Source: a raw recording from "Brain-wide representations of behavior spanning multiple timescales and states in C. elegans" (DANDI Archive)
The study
The authors record calcium across the head neurons of freely crawling adult C. elegans, with locomotion and feeding measured by a separate camera, to ask how neurons represent behaviour, over which timescales, and how this depends on the animal's state.

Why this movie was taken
It is one recording of many, not chosen for what it shows; in some animals, including this one, a single heat pulse was given about halfway. Young adult hermaphrodite, NeuroPAL strain SWF702. Nuclei carry a green calcium indicator (GCaMP, brighter when calcium rises) and calcium-insensitive red proteins. Left: GCaMP as recorded, turning with the head. Top right: GCaMP centred and rotated to hold the head roughly still. Bottom right: red markers, aligned alike; changes shared by both right panels are motion or focus. Greyscale, fixed contrast per channel. 100 volumes, about 0.6 s apart (0 to 59.55 s), from a recording of about 16 min; 0.36 µm per pixel. An infrared laser warms the worm by about 10 C for 1 s at about 16 s, gone within 3 s. Each frame is a maximum projection over depth, so nuclei can overlap; fast movement smears them. Rigid alignment leaves bending; bleaching is uncorrected. The picture may be rotated or mirrored. Neurons are not identified.

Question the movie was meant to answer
Does GCaMP brightness in head nuclei change over time, around the heat pulse or with the animal's movement, and where, beyond changes shared with the red channel?

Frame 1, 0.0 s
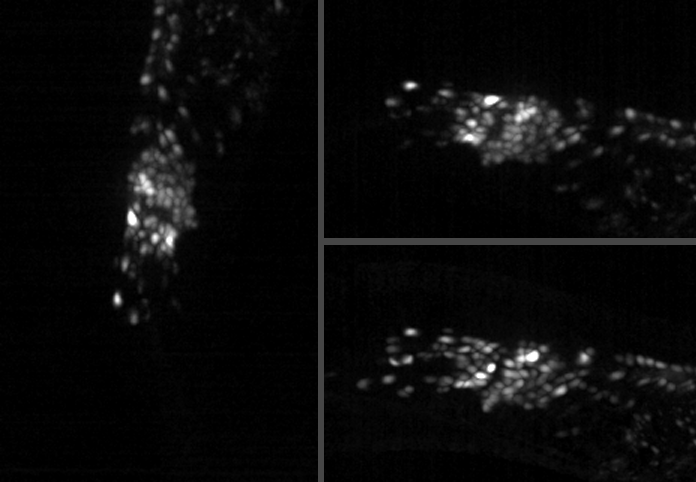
The head nervous system of an adult C. elegans is being read out nucleus by nucleus. Sensory, inter- and motor neurons are packed into ganglia around the pharynx and exchange signals in the nerve ring. When a neuron depolarises, calcium enters through voltage-gated channels, and nuclear GCaMP follows with a lag of up to seconds. In other work, much of this activity tracks forward and reverse crawling, head bending and feeding. The heat pulse will test how that ongoing activity changes: noxious warming is known to excite thermosensory neurons and drive avoidance, often a reversal.

Now, about 16 s before heating, the head is fairly straight. Sparse nuclei lie toward the nose, followed by an anterior cluster, a narrow dark gap that is probably the label-free nerve ring, then the densely packed ganglia behind it. A file of nuclei continues backward, probably the ventral cord, beside speckles seen in both channels that are likely gut autofluorescence.

GCaMP is already uneven: one nucleus at the ganglion edge by the gap, several in the anterior cluster and a group behind stand out. The edge nucleus is not comparably bright in the red markers, but one frame cannot separate high calcium from high GCaMP expression.

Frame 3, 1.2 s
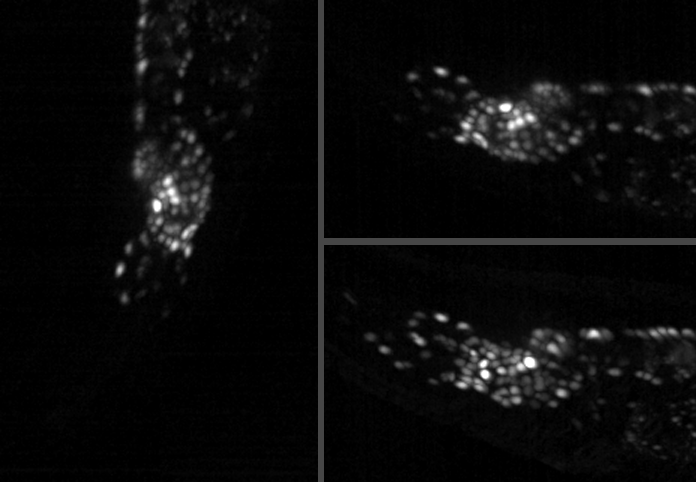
The worm bends its head within about a second while, by the locomotion record, it is crawling slowly backward. The nose swings toward the side carrying the file of nuclei, while the ganglia bow outward on the opposite side. If that file is the ventral cord, this is a ventral bend, produced by body-wall muscle shortening on that side as the other side lengthens. On the inner side, nuclei behind the main ganglia bunch into a compact group as the file draws closer. The bunching appears in both channels, so it is tissue deformation, perhaps with some roll, and not a calcium rise.

The edge nucleus by the gap stays bright in GCaMP throughout, with no matching bright red nucleus, so its signal is not a one-frame projection effect; sustained calcium and high expression both remain possible. The bright group behind it also persists. The anterior cluster loses about a fifth of its GCaMP relative to the red markers while the main ganglia keep theirs, so its calcium probably falls, although its nuclei have also been rearranged. One bend cannot link any neuron to movement.

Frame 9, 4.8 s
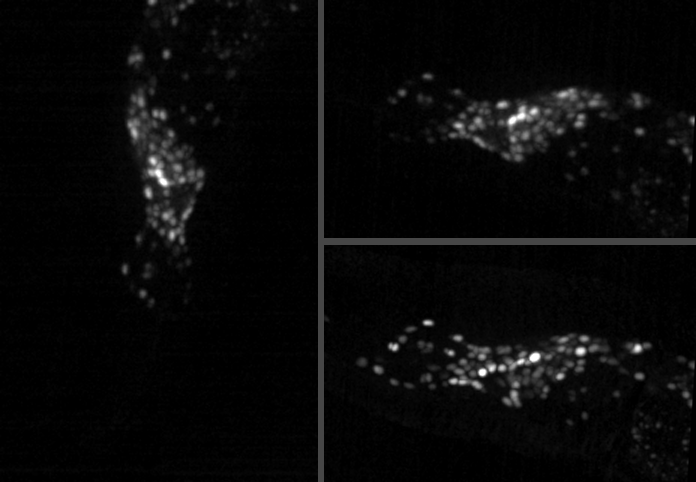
The worm ends a slow reversal at about 4.2 s, by the locomotion record, as it releases the bend and reverses its curvature at the neck: the side carrying the nuclear file, probably ventral, becomes the outer side while the nose still leans slightly toward it. Alternating contraction of opposing body-wall muscles would do this, and the neighbouring tissue is stretched. The nuclei bunched at 1.2 s spread into a long band along the outer side in both channels, supporting the earlier reading of deformation rather than calcium.

The edge nucleus by the gap now gives a good candidate for a real calcium change. It stays bright to about 2.4 s, is weaker but still distinct at 3.6 s, and is close to its neighbours by 4.8 s, while the red markers show no general dimming. High expression alone would not explain that fall, though tissue rotation or overlap could contribute. It is not alone: the anterior cluster keeps losing GCaMP relative to red, and a nose nucleus bright at first becomes faint although its red label stays clear. The group just behind the gap stays bright, so the declines are not head-wide. They accompany both the bend reversal and the end of backing, so neither can be singled out, and heating has not begun.

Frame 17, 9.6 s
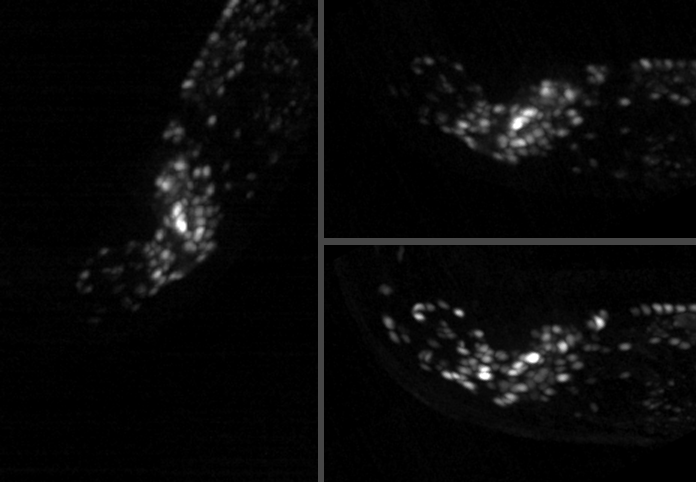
The worm holds its posture during a second slow reversal, recorded from 5.4 to 8.4 s, then starts forward and drives a sharp bend of head and neck toward the nuclear file by 9.0 s, deepening it by 9.6 s. If the file is ventral cord, ventral neck muscle is contracting again. The opposite curvature, at the neck earlier, lies farther back by 9.0 s, as a tailward-travelling bend in forward crawling would produce.

The nuclei on the inner side bunch once more in both channels, so this again reflects tissue compression.

The bright group behind the gap stays high in GCaMP through the hold and the bend, suggesting sustained calcium or high expression rather than bend-locked activity. The edge nucleus does not clearly regain its early brightness, even during the second reversal, which weakens a simple link to bending or backing, although rotation could hide it. A neuron in the ganglia near the edge away from the file brightens by about two fifths at 9.0 to 9.6 s while red nuclei there do not, so its calcium probably rises as forward movement begins. Anterior-cluster GCaMP goes on declining. Heating has not begun.

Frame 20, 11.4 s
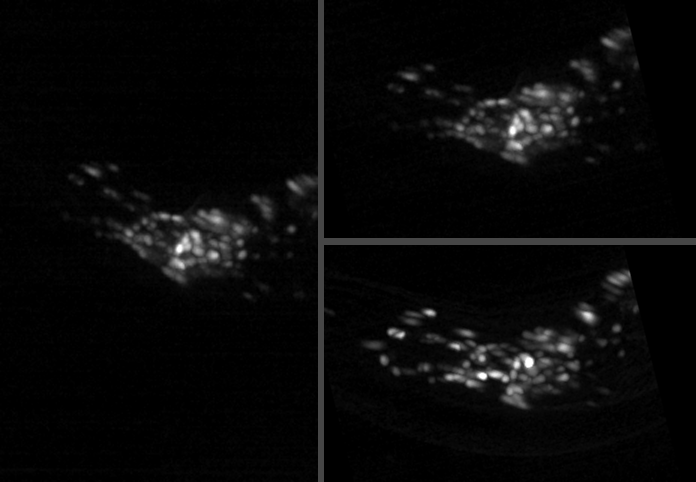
The worm crawls forward and passes its bend backward while the head starts to unbend. The neck stays strongly curved toward the nuclear file through 10.8 s, and the trunk just behind swings from the opposite curvature into the same bend. By 11.4 s the nose tissue has lengthened and partly straightened. Neck muscle on the probable ventral side contracts before the trunk muscle behind it, as expected for the forward movement in the locomotion record. The body is moving fast: nuclei streak along the file at 10.2 s and across much of the head at 11.4 s, in both channels, so dimming in the nose and blurring in the inner group are not evidence of lower calcium.

Two neurons probably gain calcium as the run begins. The one near the ganglion edge away from the file brightens further to 10.8 s, and one behind the bright group appears at 10.8 s and grows by 11.4 s; neither has a matching red rise. The bright pair behind the gap stays prominent but loses about a fifth of its light between 9.0 and 11.4 s, the first sign that it may ease when backing ends. One member lies beside the brightest red nucleus, making strong labelling a partial explanation.

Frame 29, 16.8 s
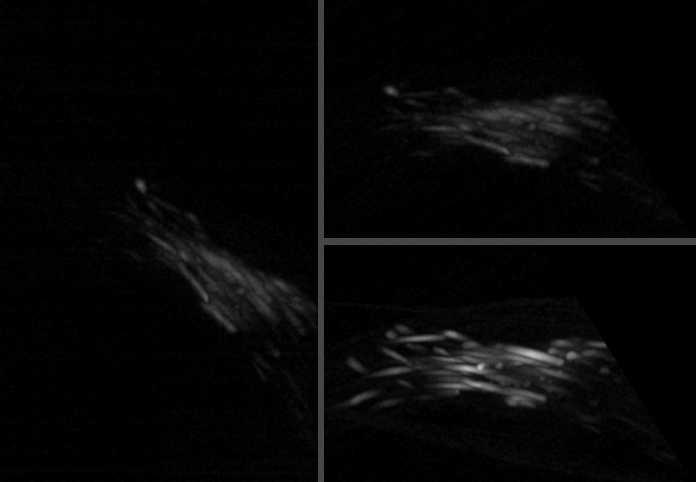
The worm begins its escape at the end of the interval, and GCaMP dims across the whole head as the pulse arrives. By 16.8 s nearly every nucleus is drawn into a lengthwise streak in both channels, and the nose lies farther back along the body line than at 15.6 s. The locomotion record starts a reversal at 16.8 s, so heat is the likely trigger; reversal is the usual first response to heating the head (PMC3703451). Head-wide GCaMP falls by roughly two fifths while total red signal falls only about 5%, so smear alone does not explain it. The same kind of dip occurs in other heated worms and not in unheated ones. It is probably weaker indicator fluorescence in the warmth, so it does not show a calcium fall, and it hides any thermosensory response.

Before that, during forward crawling, the worm unbends its head and its trunk curves the opposite way. The nucleus behind the bright group keeps brightening from 12.0 s and stays high to 16.2 s with no comparable red rise, making it the best candidate calcium rise so far. A nose nucleus also brightens from 12.0 to 15.6 s. Both begin before heating, so they are ongoing activity. The neuron near the far edge fades again by 15.6 s.

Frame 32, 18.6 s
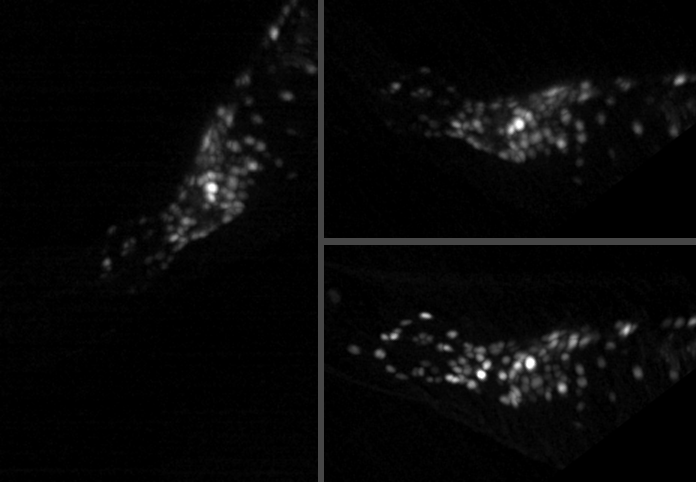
The worm backs away from the heat, and at least one neuron just behind the gap probably raises its calcium in the seconds after the pulse. A nucleus in the pair that was already prominent grows steadily in GCaMP from 17.4 to 18.6 s, becoming by far the brightest. Part of this is recovery from warming: at 17.4 s the nuclei are sharp again, yet GCaMP across the ganglia is still about a fifth below its earlier level relative to red, and it returns to normal by about 18.6 s. The pair outpaces that recovery, ending about a quarter brighter relative to the rest of the ganglia than just before the pulse. The red markers show no matching rise, though overlap with its partner could still exaggerate it. It was comparably bright during the slow reversals before heating, so a link to backing fits at least as well as sensory drive.

The neuron behind the group, high through the forward run, is low once nuclei are sharp at 17.4 s and stays low at 18.6 s, so its calcium probably fell as forward movement stopped.

The worm keeps its neck bent toward the nuclear file while the head swings round toward the line already taken by the trunk, as a head drawn backward around a body curve would do. Trunk nuclei enter view at 18.6 s, so their GCaMP cannot be called a rise.

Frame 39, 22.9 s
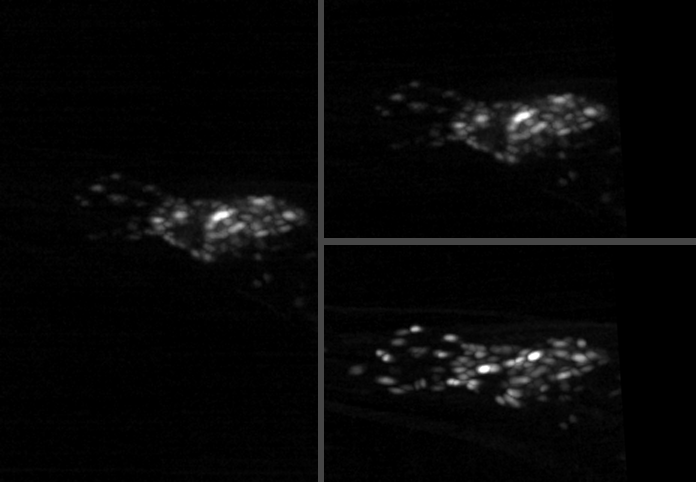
The worm probably goes on reversing, and at least one neuron behind the gap keeps its calcium high after the heat has gone. At 18.6 s the trunk behind the ganglia is bowed outward on the side of the nuclear file. The neck then straightens, and by 22.3 to 22.9 s this curvature lies within the ganglia, whose rear end now turns the other way. A bend moving from trunk toward head fits backward crawling, strengthening the earlier reading, although the trunk leaves view.

The bright nucleus stays prominent through all this in GCaMP. Its partner looks stronger near 19.8 to 20.5 s, but overlap is likely. Smear explains their stretched shape at 21.7 and 22.9 s, since red nuclei elongate too. Calcium persisting through the reversal suits a command or state signal better than brief thermosensory drive, though slow decay is possible.

An anterior-cluster nucleus becomes more distinct in GCaMP from about 19.2 s. The strongly red nucleus nearby was already bright, so a calcium rise is possible, though rotation could have exposed it.

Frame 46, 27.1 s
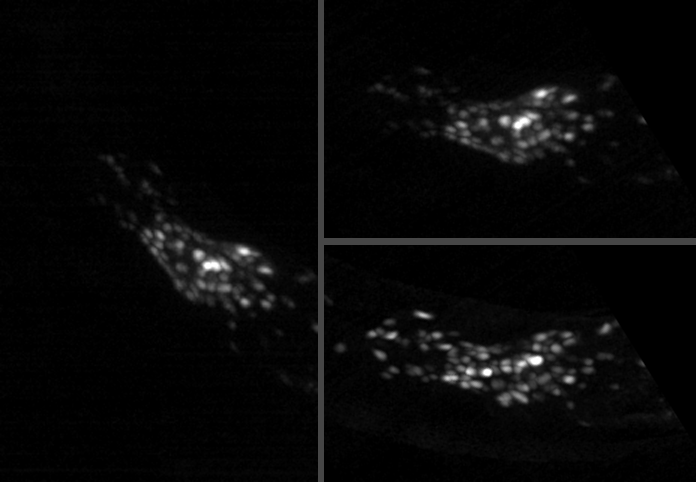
The worm keeps backing, by the locomotion record, while it swings its whole head to a new heading, mostly between 22.9 and 25.3 s, and the head keeps much of its shape. By 27.1 s the head is more clearly concave on one side through the ganglia. A reversal following a curved track would do this. More trunk nuclei come into view, but no bend can be followed along the body.

The neurons of the bright pair behind the gap stay prominent in GCaMP about ten seconds after the pulse. Sensor decay alone is now less likely, so activity sustained with the reversal fits better, although strong labelling and overlap with the brightest red nucleus contribute.

Farther back, an edge nucleus on the concave side brightens from about 24 to 27.1 s without a comparable red rise. Its calcium probably increases, though compression may stack nuclei there. Because the worm was already backing for several seconds, this is a late addition and not part of the reversal's start. Nose nuclei have faded in GCaMP through the interval while their red label is steady; this continues a decline of the nose signal from before and during the pulse, so a calcium fall is possible, and a fresh effect at 27.1 s is not needed.

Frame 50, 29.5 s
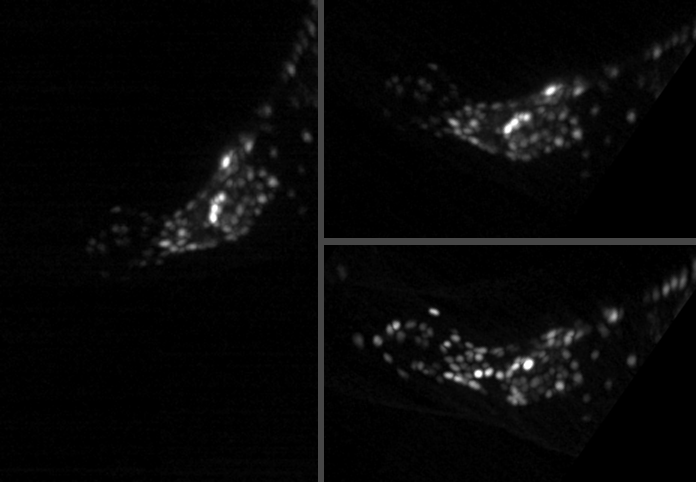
The worm curls its body toward the nuclear file, probably its ventral side, while still moving backward by the locomotion record. At 27.1 s the trunk behind the ganglia leads away from that side. By 29.5 s it has swung across, the file runs along the inner edge of one long curve, and the whole head has turned to a new heading. The trunk is largely out of view in between, so the direction in which the bend travelled cannot be read. In other heated worms a deep turn often follows the reversal (PMC3703451), but here backing continues, so this is a bend within the reversal and not yet the turn that ends it.

The edge nucleus on the concave side stays bright in GCaMP and stands out more from 27.7 s, while nearby red nuclei remain moderate. That strengthens the calcium-rise reading; its link to ventral bending is only a guess from one curl. The group behind the gap forms a bright chain, partly through rearrangement, and stays high, as it has through the whole reversal.

Nose nuclei remain faint in GCaMP although their red signal is sharp, so smear no longer explains this; lower calcium is possible.

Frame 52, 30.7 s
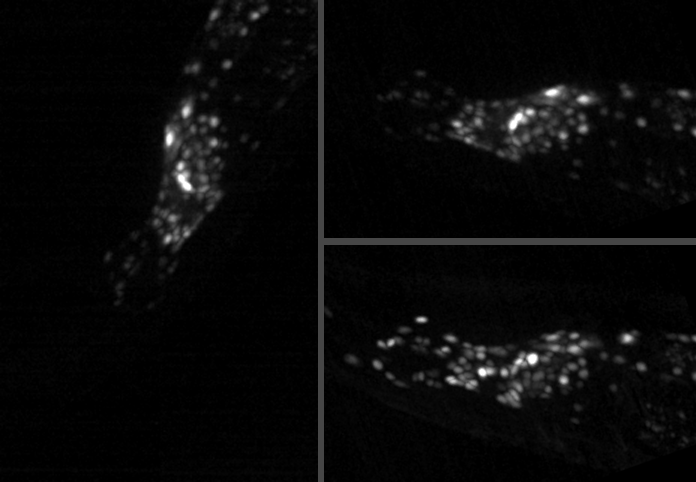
The worm releases most of the curl it had just made, still backing by the locomotion record. The trunk behind the ganglia swings away from the nuclear file within 0.6 s, and by 30.7 s a slight concavity remains at the neck while the ganglia bow outward on the file side. Probable ventral muscle is relaxing as the opposite side shortens. The rear has reversed its curvature before the neck, as expected when body bends run from tail to head in backward crawling.

A second neuron along the file-side edge, just behind the bright one, probably raises its calcium: its GCaMP increases at both steps, while nearby red nuclei show no comparable rise. Its tissue is being released from compression, so stacking is a poor explanation, although rotation is not excluded. The first edge neuron stays bright through the unbending, which weakens a tight link to ventral bending, but slow calcium or sensor decay could outlast a bend this brief.

The group behind the gap stays high, and nose nuclei remain faint despite clear red signal.

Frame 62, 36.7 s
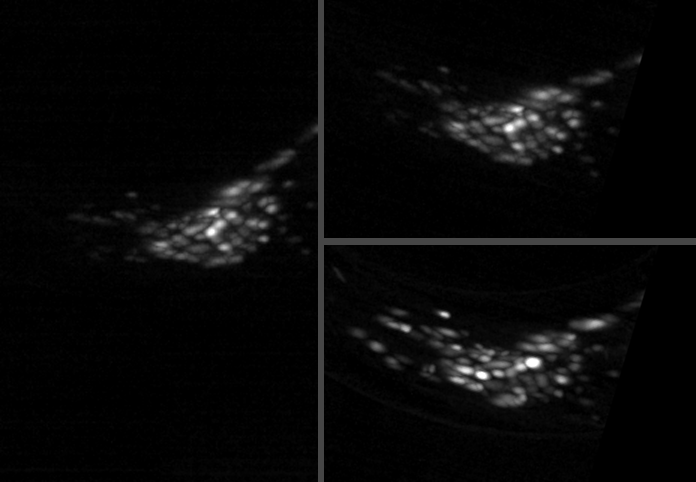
The worm ends its reversal at about 33.1 s and crawls forward, by the locomotion record, and several neurons change with it. Two neurons on the file-side edge of the ganglia, bright to about 33 s, lose most of their recent GCaMP signal by 36.7 s, so their calcium probably falls about 17 to 20 s after the heat pulse. Nearby red markers show no comparable loss, and the fall is already clear at 35.5 s while nuclei are sharp. Rotation could contribute, but the rise and fall over several seconds fits a calcium transient better than strong labelling.

As those neurons fade, a neuron near the ganglion edge away from the file nearly doubles in GCaMP between 31.9 and 33.7 s without a red rise. It occupies the place of the one that brightened when the worm went forward before heating. The pair behind the gap starts to weaken by 36.1 s, before smear sets in, so a modest calcium fall is likely.

Meanwhile the neck bends progressively toward the nuclear file, and by 36.7 s the trunk has swung into the same curve, as in forward crawling. The edge neurons dim as this probable ventral bend deepens, so they do not simply report ventral curvature; activity tied to the late reversal fits better, but rests on one event.

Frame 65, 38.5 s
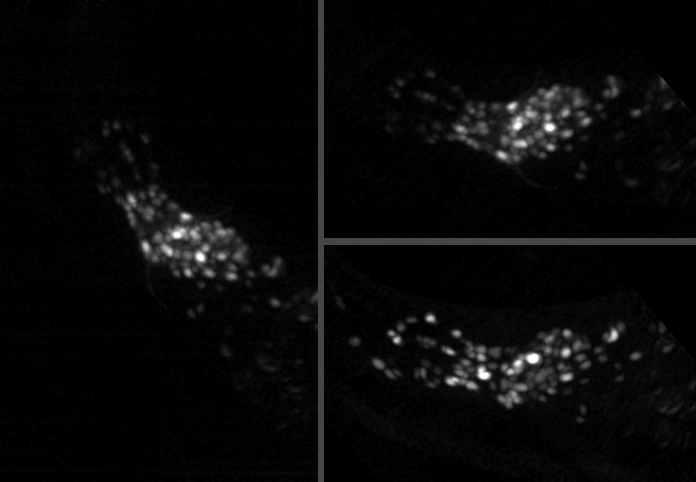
During the forward run, at least one neuron in the middle of the ganglia, behind the bright group, probably raises its calcium. In GCaMP it is modest at 37.3 s, clearer by 37.9 s and among the brightest nuclei at 38.5 s. The red markers show only weak label there, and the brightest red nucleus lies nearer the gap, so strong labelling is unlikely to explain the rise. It sits at the same place relative to that red landmark as the neuron that brightened from 10.8 s before the pulse, and both rises fall within forward crawling, so this is probably one neuron active in forward movement and not a response to heat. Another neuron, on the edge by the gap and away from the file, begins to brighten as well.

The worm meanwhile swings its trunk away from the nuclear file while the neck stays bent toward it. The locomotion record shows steady forward movement, so this trunk swing is not a sign of backing.

The bright group is weaker than before even once its nuclei sharpen at 37.9 to 38.5 s, so its dimming at 36.7 s was partly a real fall. No file-side edge neuron regains its earlier prominence, supporting the transient, and nose nuclei remain faint despite clear red.

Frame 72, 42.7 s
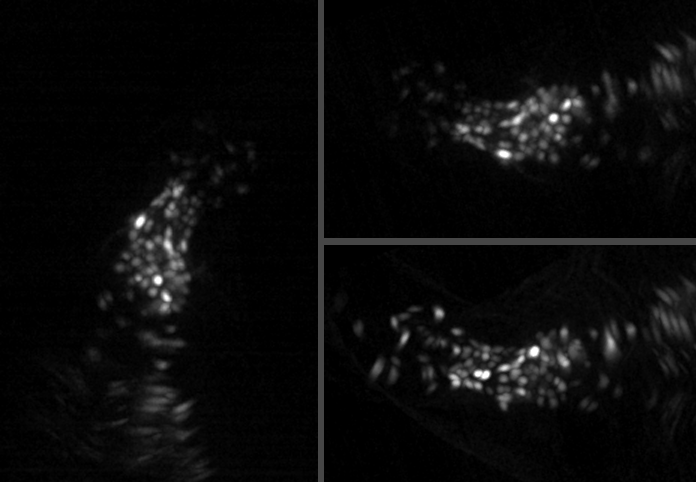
As the worm runs forward, a second neuron raises its calcium while activity fades in the group that was bright through the reversal. A nucleus at the ganglion edge by the gap, on the side away from the nuclear file, continues its rise from 38.5 s and is among the brightest by 40.9 to 42.7 s, with no comparable red rise. It lies on the opposite edge from the edge neuron bright at 0 s, so it is a different cell. A thin process runs tailward from it. If the file is ventral, this neuron is dorsal, and it peaks about 9 s after forward movement resumed. That matches RID, a dorsal-ganglion neuron that is low in reversals and rises in forward runs with a lag of about 10 s (PMC5120884), but the identity is a guess.

The pair behind the gap keeps weakening although the brightest red nucleus nearby does not, so a real calcium fall is likely, though rotation could contribute. The mid-ganglion neuron stays high, and one behind it may have joined.

The worm held a gentle curve through most of this, then, between 42.1 and 42.7 s, abruptly bent its head toward the file while the trunk swept sideways, smearing in both channels. The edge rise precedes this swing, so it is not a consequence of it.

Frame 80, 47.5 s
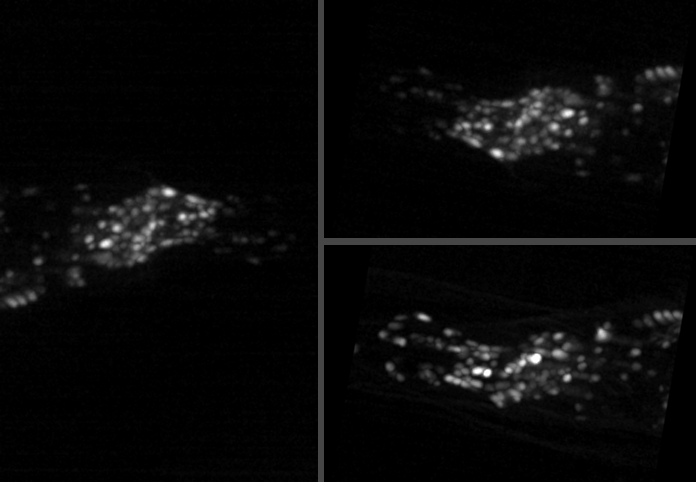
The forward run continues while the set of active neurons shifts. The mid-ganglion neuron probably loses calcium while the neuron just behind it stays high. In GCaMP the first is brightest to 43.3 s, weaker from 44.5 s, and only moderate by 47.5 s, apart from a partial recovery at 46.9 s. Its neighbour shares the same motion yet remains prominent and becomes the brighter of the two, so rotation or refocus alone explains this poorly. The edge neuron by the gap stays bright but looks weaker by 47.5 s, and the elongated pair sinks further although the strongly red nucleus nearby does not. In the anterior cluster, one nucleus over strong red label gains clearly in GCaMP between 42.7 and 45.7 s, with red unchanged, so its calcium probably rises.

The worm holds its gentle curve until 45.7 s, then swings its head toward the nuclear file by 47.5 s with little change of head shape. The file nuclei, stretched lengthwise until 46.9 s, become closely stacked in both channels, which suggests shortening of trunk muscle on the probable ventral side. The edge neuron stays high through both hold and turn, so it follows the run and not either posture. By the locomotion record the worm is still moving forward.

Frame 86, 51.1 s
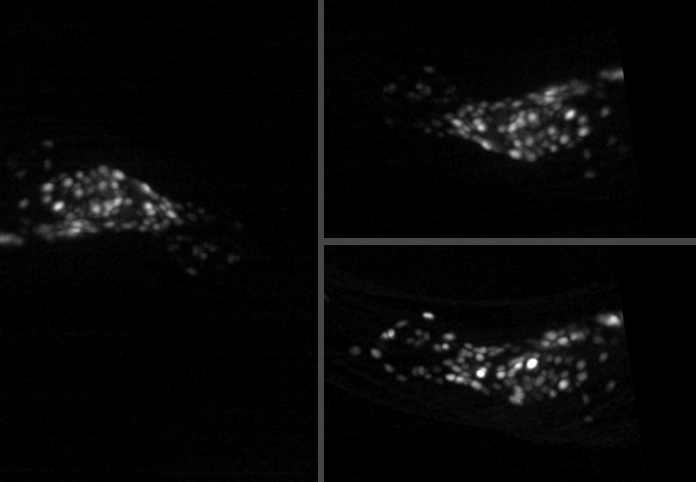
The worm slows its forward run and starts to back at 50.5 s, by the locomotion record, and the neurons of the run begin to lose calcium. The edge neuron by the gap stays strong in GCaMP to 48.7 s, then fades from 49.3 s and is close to its neighbours by 51.1 s. The mid-ganglion neuron recovers briefly at 48.1 to 48.7 s, then sinks back. Neither change has a red counterpart, although rotation could contribute. Both fades begin a second or more before backing, so they accompany the slowing and are not consequences of the reversal. The neuron behind the mid-ganglion one stays prominent, and the anterior nucleus that had brightened is high to 50.5 s, so a general focus change is unlikely.

The worm meanwhile swings its trunk away from the nuclear file by 48.7 s, holds it there to 50.5 s, then sweeps it back within 0.6 s into the neck's curve, so probable ventral muscle shortens again. The file nuclei stretch in both channels, showing movement or deformation. The edge neuron's fade starts before this return, and the persistent neuron ignores both postures, so neither simply reports bending.

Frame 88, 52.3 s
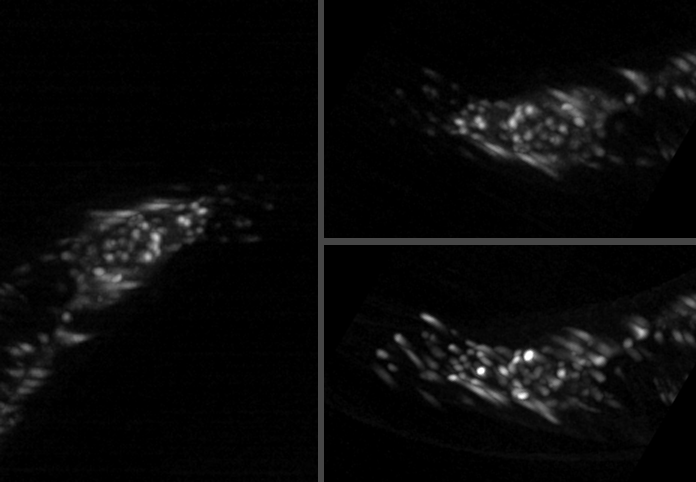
The worm pulls backward quickly and carries the probable ventral bend farther into its trunk. Nuclei through the ganglia stretch lengthwise at 51.7 s in both channels, just after the locomotion record turns to backing at 50.5 s. The trunk, just returned to the neck's curve at 51.1 s, leads more steeply toward the file side, and by 52.3 s the whole head has taken a new heading with more trunk in view. Sustained shortening of probable ventral muscle would do this, though stage motion may add to the shift.

The anterior nucleus that was bright at the end of the forward run weakens in GCaMP by 52.3 s while its red label is as strong as at 51.1 s, so its calcium probably falls as the worm backs. Other changes cannot be read. The persistent neuron no longer stands out at 52.3 s, but nuclei along both edges of the ganglia are still streaked in red while central ones are sharp, as expected if motion occurred partway through the depth scan. The chain behind the gap looks relatively prominent, probably because its nuclei are among the sharp ones; it is scarcely brighter than before the reversal.

